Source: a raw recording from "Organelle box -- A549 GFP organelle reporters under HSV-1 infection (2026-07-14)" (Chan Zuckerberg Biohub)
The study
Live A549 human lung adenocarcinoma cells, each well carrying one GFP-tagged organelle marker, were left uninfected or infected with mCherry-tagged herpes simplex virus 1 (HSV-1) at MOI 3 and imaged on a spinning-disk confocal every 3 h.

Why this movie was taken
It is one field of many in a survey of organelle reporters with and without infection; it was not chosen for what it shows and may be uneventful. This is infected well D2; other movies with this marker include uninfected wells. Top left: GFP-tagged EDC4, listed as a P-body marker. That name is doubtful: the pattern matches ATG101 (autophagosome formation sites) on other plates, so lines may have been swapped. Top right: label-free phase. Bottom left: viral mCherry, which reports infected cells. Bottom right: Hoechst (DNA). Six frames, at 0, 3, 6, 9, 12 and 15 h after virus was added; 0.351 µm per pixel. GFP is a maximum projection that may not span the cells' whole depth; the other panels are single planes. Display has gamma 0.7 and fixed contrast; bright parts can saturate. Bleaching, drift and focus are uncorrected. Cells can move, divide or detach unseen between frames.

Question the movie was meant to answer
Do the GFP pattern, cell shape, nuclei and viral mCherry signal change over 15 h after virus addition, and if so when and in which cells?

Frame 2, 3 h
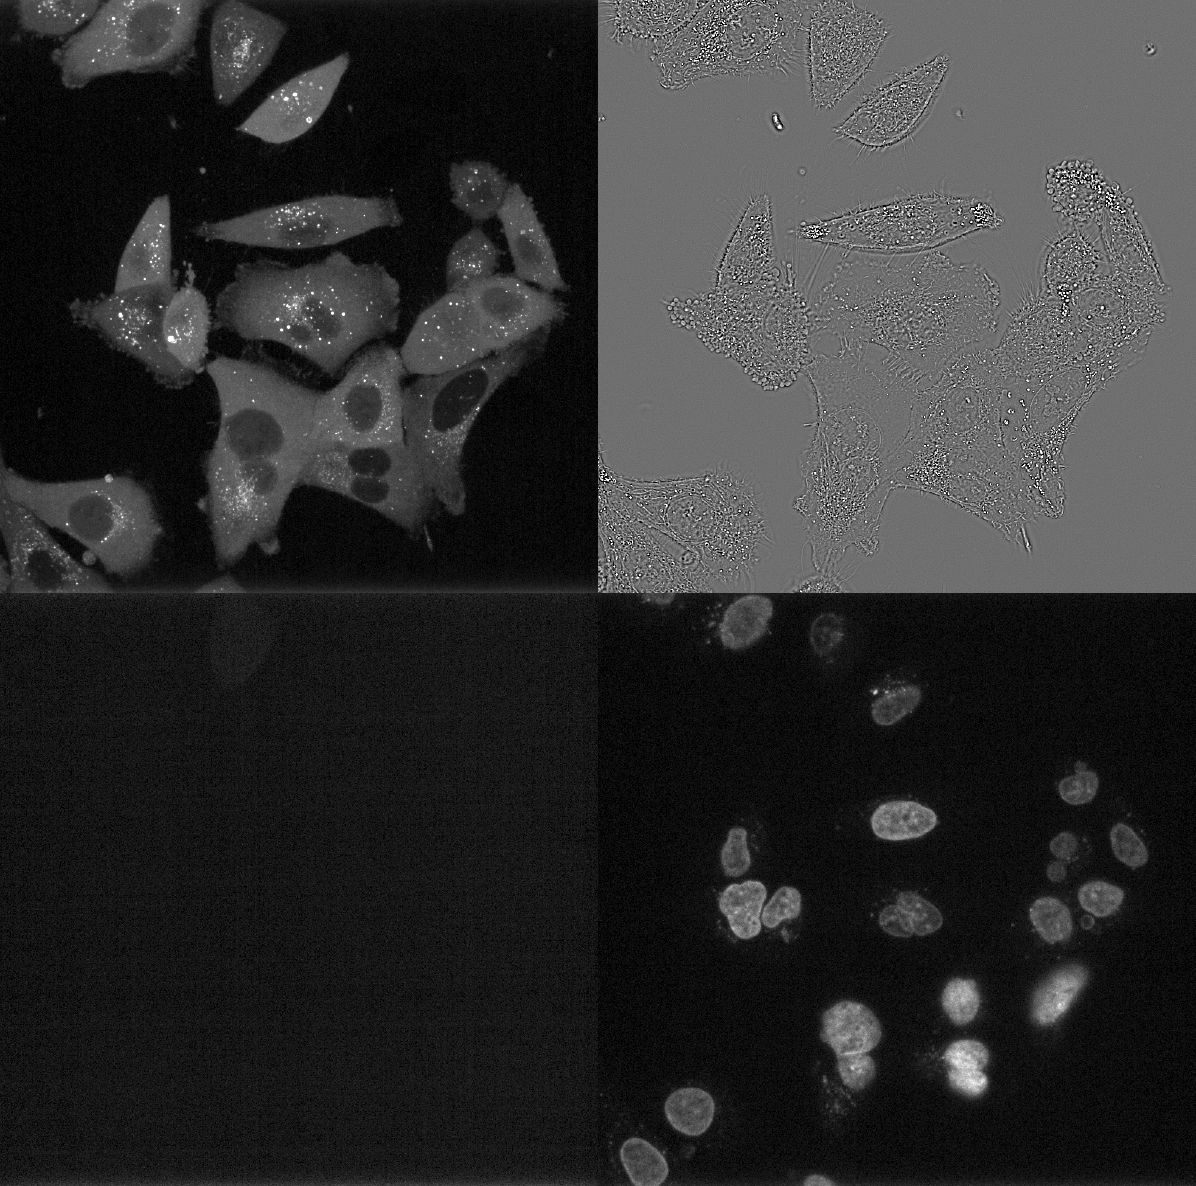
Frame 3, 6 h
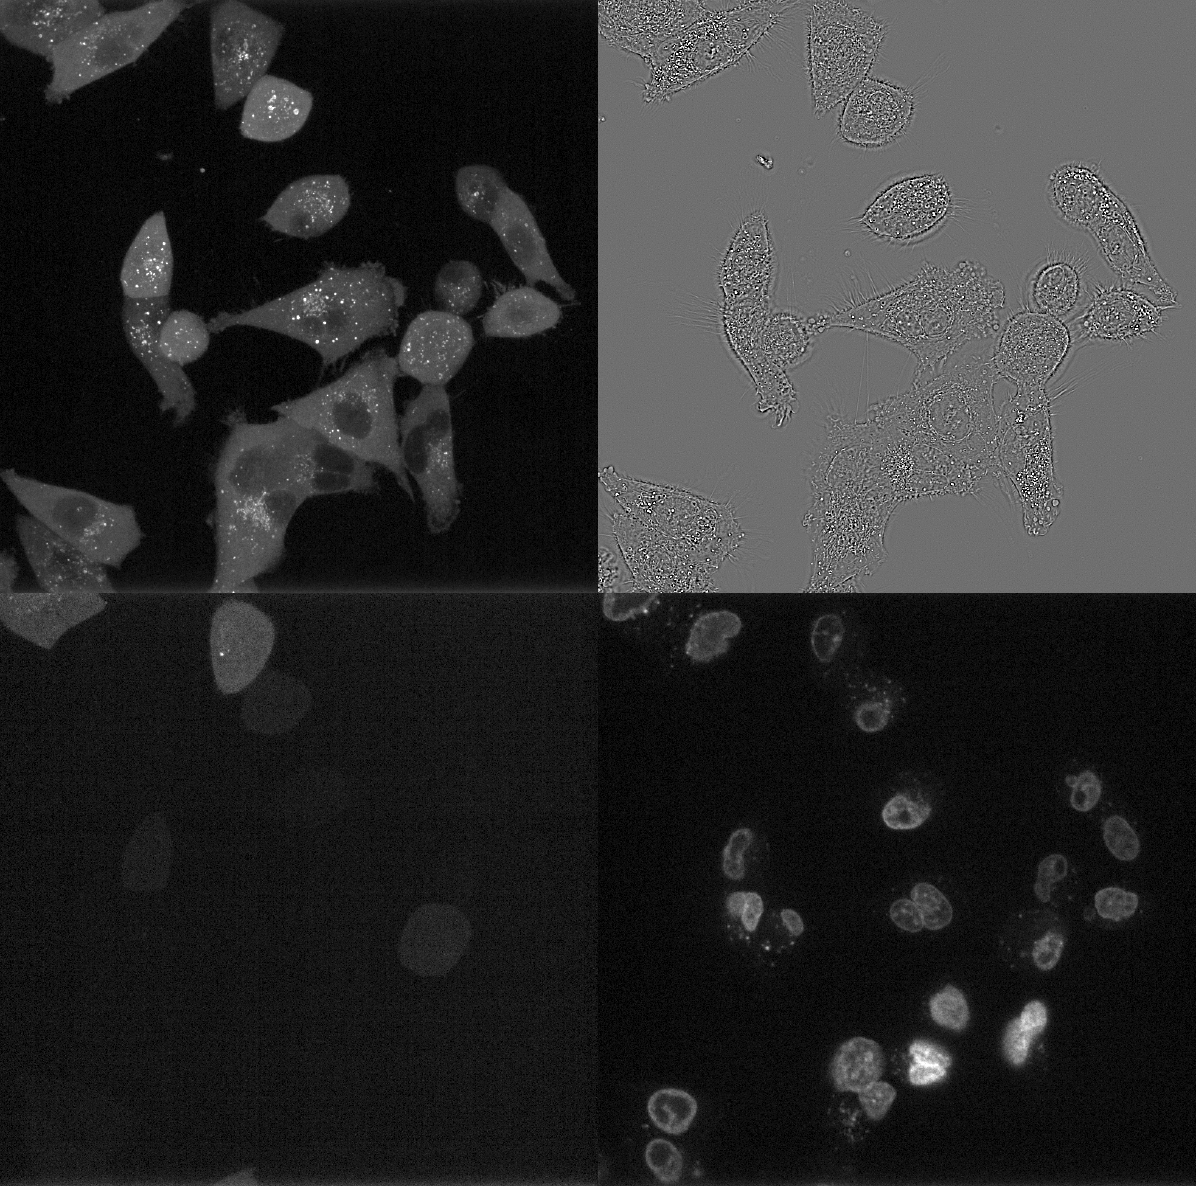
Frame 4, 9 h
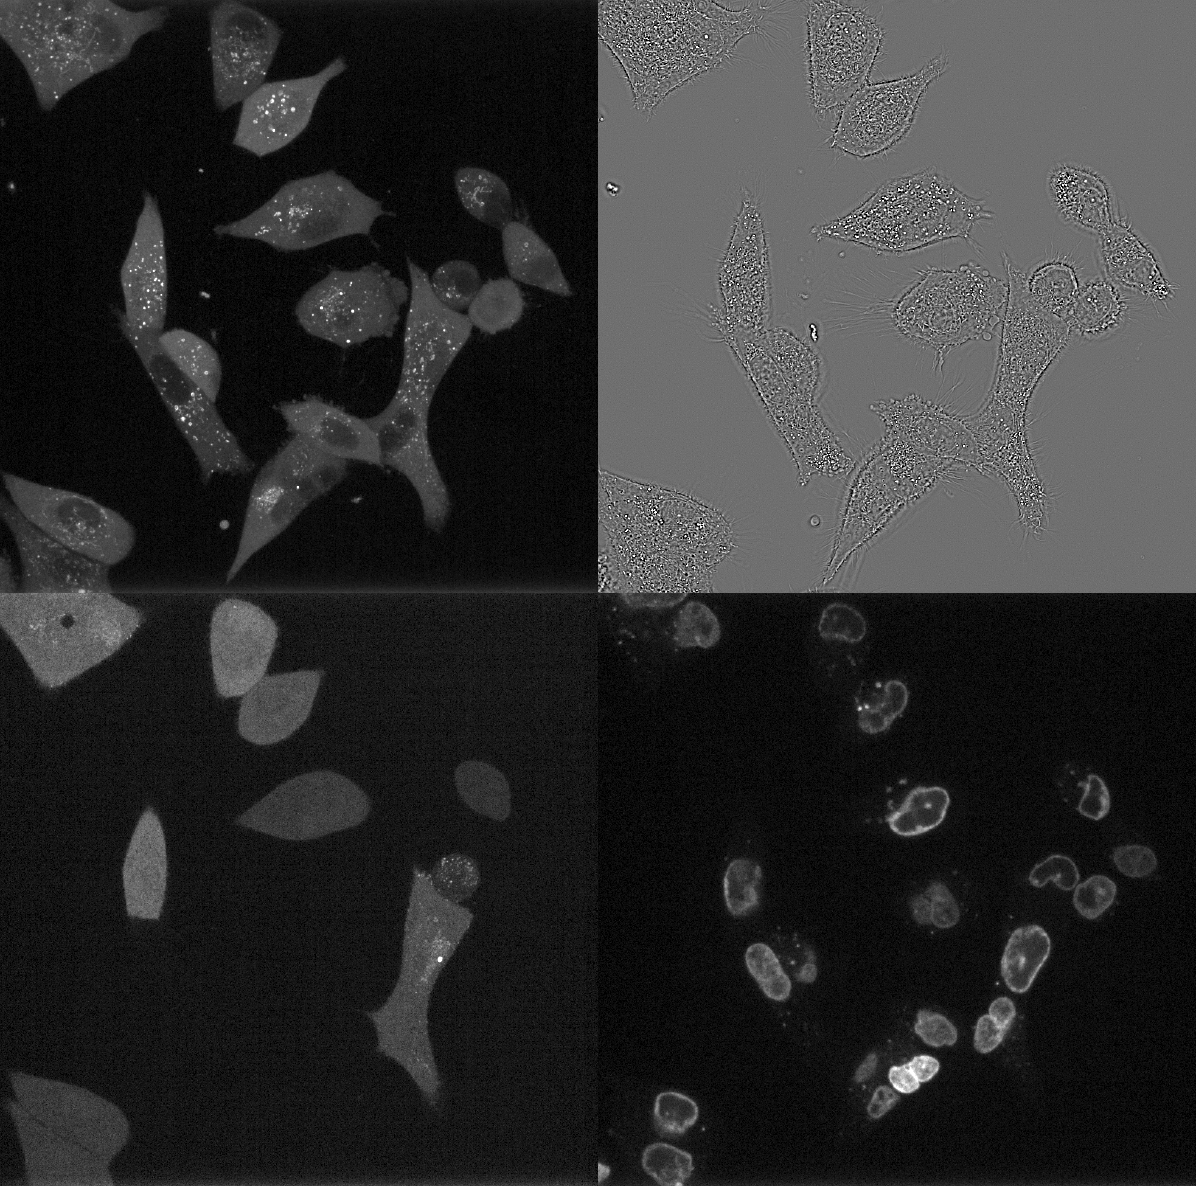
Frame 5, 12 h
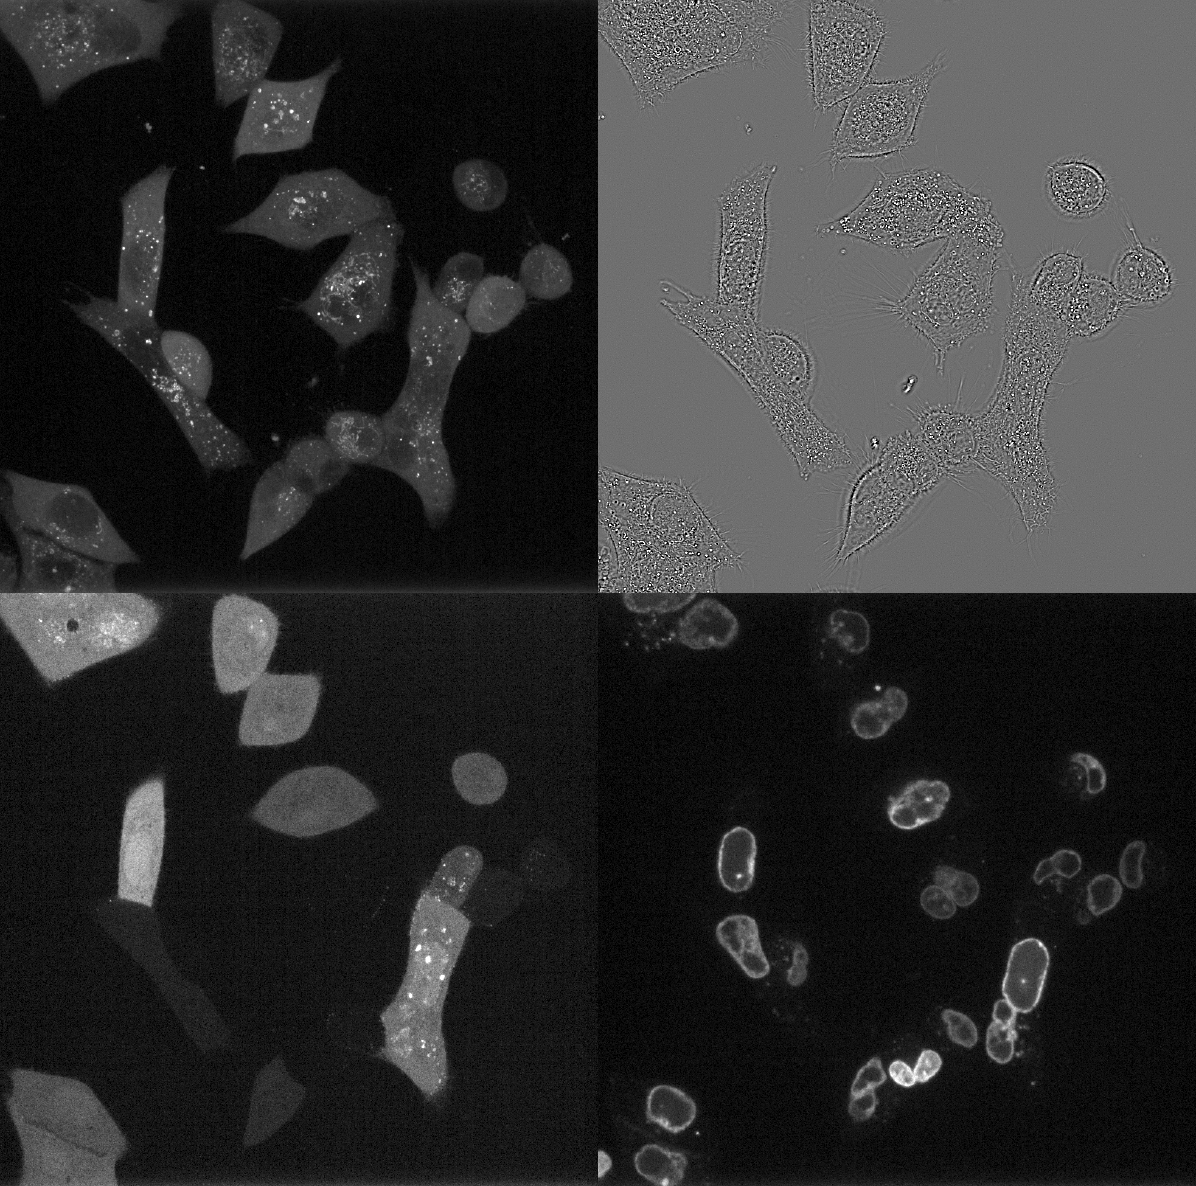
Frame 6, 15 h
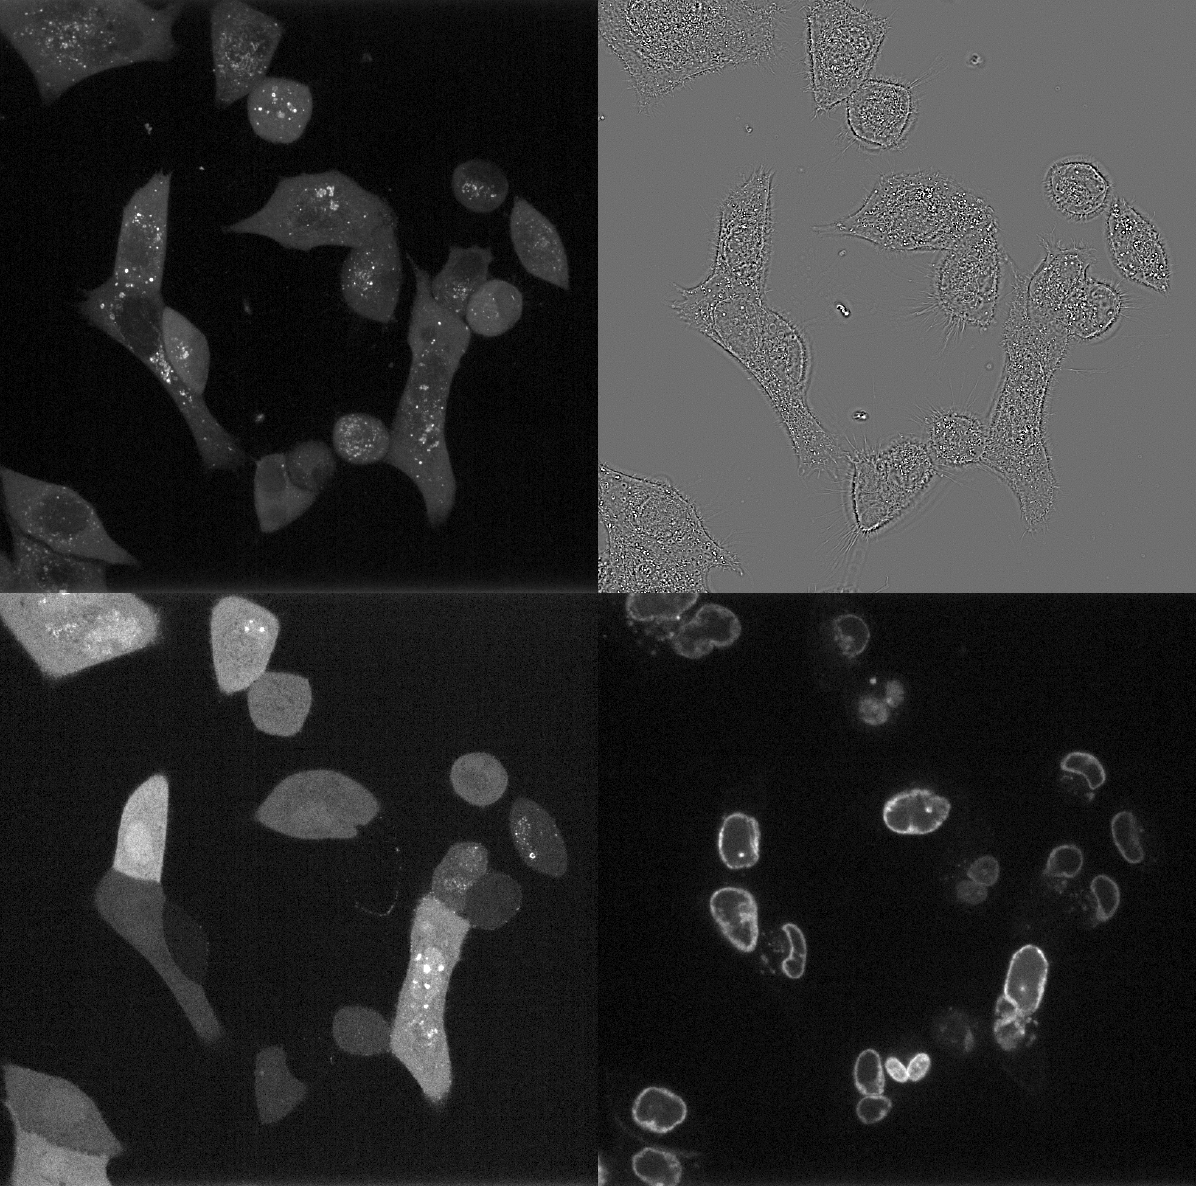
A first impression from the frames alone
A second apparent fusion, in which the formerly dark partner's bright, filled nuclei become dim and partly rimmed. Seen: at 6 h the dark lower cell has bright, filled Hoechst. At 9 h continuous mCherry surrounds these nuclei, which are much dimmer and later look rimmed, while the similar bright paired nuclei of the nearby mCherry-dark lower-cluster cell stay bright and filled to 15 h. Inference: a heterokaryon in which viral factors or genomes from the infected partner rapidly reorganise a recipient nucleus. Recipient infection already under way, or a focus change on spreading, could give the same picture.

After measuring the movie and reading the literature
Infected cell seems to merge with dark neighbour
Between 6 and 9 hours a herpes-infected cell and a neighbour without viral signal appear to become one mCherry-filled body, but the neighbour's nucleus changing from bright and filled to dimmer over those three hours is no more than a change of focus would give, and only later does it look edge-bright like other infected nuclei.

The nuclear claim, as made for 6 to 9 h, fails the main test available. In uninfected nuclei the rim-to-centre ratio rises as a nucleus comes into focus (184 steps). For the sharpening seen in this recipient, focus predicts a gain of 0.47; the gain was 0.40. Its brightness falls 27%, from a 6 h peak back to its 0 h level, and 16% of uninfected nuclei drop as much. An unmerged dark neighbour makes a similar change. The donor nucleus's apparent area falls from 2608 to 1043 px and returns to 2690 as its cell rounds and spreads, so one optical plane could have produced the step.

The merger is better supported. At 6 h mCherry stops at the contact; at 9 h it runs through one body, about 140-165 at the top and 107-133 at the bottom, with nearly level GFP. Another touching pair keeps a sharp mCherry step for hours. Against it, GFP boundaries also vanish between cells in an uninfected well, and the projection can hide overlap. I put fusion at 70%. Membranes are unlabelled and three hours are unseen.

Three independent apparent mergers were found by eye in four infected movies, two of which overlap. Two recipients began with filled nuclei; one, in well C2, gained more rim than focus predicts (+4.3 sd), the present one did not, and the third recipient, already fairly even at 6 h, changed the other way. That is one of two, too few for a rule.

By 12 h the recipient's lobes look edge-bright (whole-pair ratio only 1.01), while 0-3% of uninfected nuclei exceed 1. This is probably infection biology. But at MOI 3 the partner may already have been infected: filled nuclei in cells just turning mCherry-positive without a noted merger gain this much in about 3 of 6 steps, those that stay dark in 4 of 41, controls in 2 of 153. Cause is therefore untested.

No paper accompanies the data. The nearest opened work, PMC6832731, shows chromatin moving to the nuclear edge in live HSV-1 infection with this timing; syncytia are described in PMC10675736. What may be left is a live record of a dark partner's nucleus through an apparent merger. Z-stacks at minutes-scale with a partner-specific label and a replication-compartment marker would decide; none can be run here.

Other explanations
1) Focus or height change. Accounts fully for the 6-9 h rim gain here (expected 0.47, seen 0.40) and probably most of the dimming. About 80% for the 6-9 h step. Against: lobes look rimmed at 12 h; C2 exceeds the focus expectation. Caveat: a real rim also raises edge sharpness, so this correction can overcorrect.

2) Recipient already infected, mCherry not yet visible. For: MOI 3; filled, mCherry-dark nuclei that stay dark in infected wells gain at least 0.40 in 3 h in 4 of 41 steps against 2 of 153 in controls; those turning mCherry-positive do so in 4 of 7 listed, one a wrong link, so 3 of 6. Against: nothing decisive; the 6 h nucleus was blurred. About 55% as cause of the late rim.

3) No fusion: overlap, close contact, or the lower cell turning on by itself. For: an uninfected well shows GFP boundaries disappearing too; mCherry is one plane. Against: continuous mCherry, fast gain, and sharp mCherry steps kept by another touching pair. About 30%.

4) Nuclei swapped. Against: lobed shape and GFP exclusion carry over. About 15%.

5) Fast reprogramming of a naive nucleus by transferred viral factors or genomes. For: C2 event, 1 of 2. Against: this event and D2_6. About 12%.

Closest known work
Nearest opened: PMC6832731 (passages read). Live Hoechst and EYFP-ICP4 imaging of HSV-1 in Vero cells; replication compartments grow from about 4 h and host chromatin moves to the nuclear edge. Same: rim and timing. Differs: no fusion, no recipient nucleus.
PMC10675736 (passages read): HSV-1 strains form syncytia in Vero cells, fixed at 24 h. Same: infection-induced fusion. Differs: no live tracking of a dark partner.
PMC13757682 (passages read): review stating chromatin displacement to the nuclear periphery.
PMC9431706 and PMC5977213 (opened): no matching passage on fused cells.
Abstracts only: PMC5378911, PMC5473834 (margination); PMC10535440, PMC3131258 (syncytial HSV-1).
Left as new: at most a live record of a dark partner's nucleus through an apparent merger; no such report was found, but title-and-abstract search of open papers is a weak test.

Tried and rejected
Summed Hoechst for identity: donor plus recipient 890k at 6 h, 875k at 9 h, but one plane makes this possibly coincidental. Lobe-wise boxes captured the 6 h lobes poorly; those values are not used. The V-shaped pair was rejected as a clean control. Nearest-neighbour links gave at least one wrong pair, so ranks and the turning-on counts are approximate. C2_12 and C2_15 were not counted separately: overlapping fields (correlation 0.84 at the edge of the search range; an earlier attempt in a check used the wrong sign and printed nothing). Loss of a GFP boundary was rejected as evidence on its own because it occurs in an uninfected well.
Processing: the GFP maximum projection can hide a boundary between overlapping cells; the single Hoechst plane can by itself produce bright-to-dim and filled-to-rimmed steps; fixed contrast and gamma were undone, and saturation was at most 3% of pixels and not in the recipient. Bleaching is uncorrected.

